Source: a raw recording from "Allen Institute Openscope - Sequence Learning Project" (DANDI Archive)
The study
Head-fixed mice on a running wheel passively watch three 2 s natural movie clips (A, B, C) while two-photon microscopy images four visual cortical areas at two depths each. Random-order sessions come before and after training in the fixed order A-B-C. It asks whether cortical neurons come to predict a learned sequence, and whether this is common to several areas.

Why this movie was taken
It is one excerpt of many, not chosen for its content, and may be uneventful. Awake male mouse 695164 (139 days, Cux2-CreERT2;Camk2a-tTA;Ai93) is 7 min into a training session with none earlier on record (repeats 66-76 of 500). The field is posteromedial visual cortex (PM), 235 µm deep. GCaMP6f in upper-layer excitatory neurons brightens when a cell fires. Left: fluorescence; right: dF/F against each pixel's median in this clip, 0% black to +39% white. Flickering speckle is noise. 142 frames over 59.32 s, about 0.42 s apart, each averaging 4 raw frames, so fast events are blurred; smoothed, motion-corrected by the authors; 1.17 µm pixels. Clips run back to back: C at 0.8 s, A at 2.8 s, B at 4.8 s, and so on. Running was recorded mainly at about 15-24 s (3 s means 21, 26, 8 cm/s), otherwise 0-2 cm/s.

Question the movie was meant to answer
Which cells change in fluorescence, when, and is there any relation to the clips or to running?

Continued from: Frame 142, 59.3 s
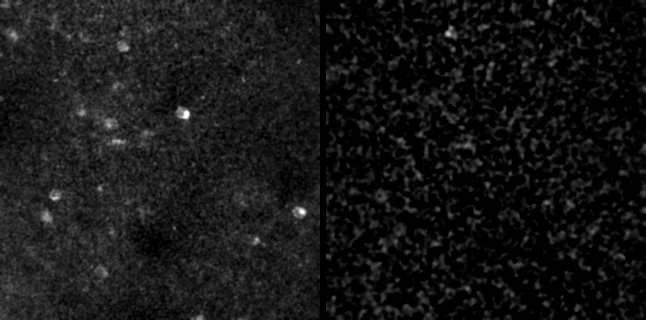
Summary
Layer 2/3 excitatory neurons in PM combine visual and other cortical input under local inhibition. When a cell bursts, calcium enters and GCaMP6f brightens, then dims as calcium is cleared. In population imaging most single spikes go undetected (PMC8060029), so these events are probably bursts. Firing was sparse and staggered. The upper neuron dominated early (about 0.4-5.5, 8.4-11.4 and 12.6-17.7 s), with some bursts spreading into dendrites, and fired again at 28-29, 51.7, 53.0 and 57.6 s. Two adjacent central neurons fired separately: one near 5.0 and 10.9 s, the other near 2.9, 21.0 and 23.6 s. A lower-edge neuron burst at 10.1, 14.3, 32.4, 38.3-39.1, 40.4-40.8, 50.5, 52.6 and 56.4 s; a second edge neuron about 40 µm away burst once, at 18.5 s. A left-of-centre soma fired about eleven times. The neuropil brightened briefly across the field at 2.5-2.9 and 13.5 s, both times with the upper neuron's dendritic bursts.

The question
Partly. The movie shows which cells brighten and when, but not what drives them. The best clip-related candidate is the lower-edge neuron, bright late in five of ten Cs and never strongly in B. Shuffling its timing within cycles rarely gave such locking (p about 0.001, before allowing for the 23 sites tested). It also fired late in three As, so it is not strictly C-tuned. The left-of-centre neuron fired in the second half of four Bs, but also in C and late A. No clip onset recruited an obvious group.

Running did not recruit one either: 7.5% of cell samples were active during running and 5.5% outside it. A few cells, including the second edge neuron, fired strongly only at 16-19.5 s, yet the field quieted during fast running, and strong bursts occurred at rest. With one running bout, clip drive, anticipation and chance cannot be separated.

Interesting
1. The upper neuron's thin dendrites dimmed before its soma (2.9-3.4 and 13.5-13.9 s). Faster dendritic clearance, from their high surface-to-volume ratio, could explain this. No tissue or focus shift was detected, and another neuron did the same in a recording three days later. Confidence is moderate, because somatic firing may have outlasted dendritic entry. Fast volumetric imaging of soma and dendrites would test it.

2. The upper neuron and the distant right-edge soma brightened together at 51.7, 53.0 and 58.0 s. They could share input or tuning. Confidence is low: over the whole minute their signals were nearly uncorrelated, and the matching pair three days later did not co-fire. Correlations across all 500 repeats, compared with trial-shuffled data, would separate shared tuning from trial-by-trial co-firing.

3. The brightest central soma showed only one clear event (about 53-55 s). Its high baseline does not hide firing: three days later the cell in the matching position repeatedly passed a 52% ceiling and filled its dendrites. It was probably just quiet here. Confidence is fairly high for that, low for why it changed; experience, state or drift could each contribute. Tracking it through every session would help.

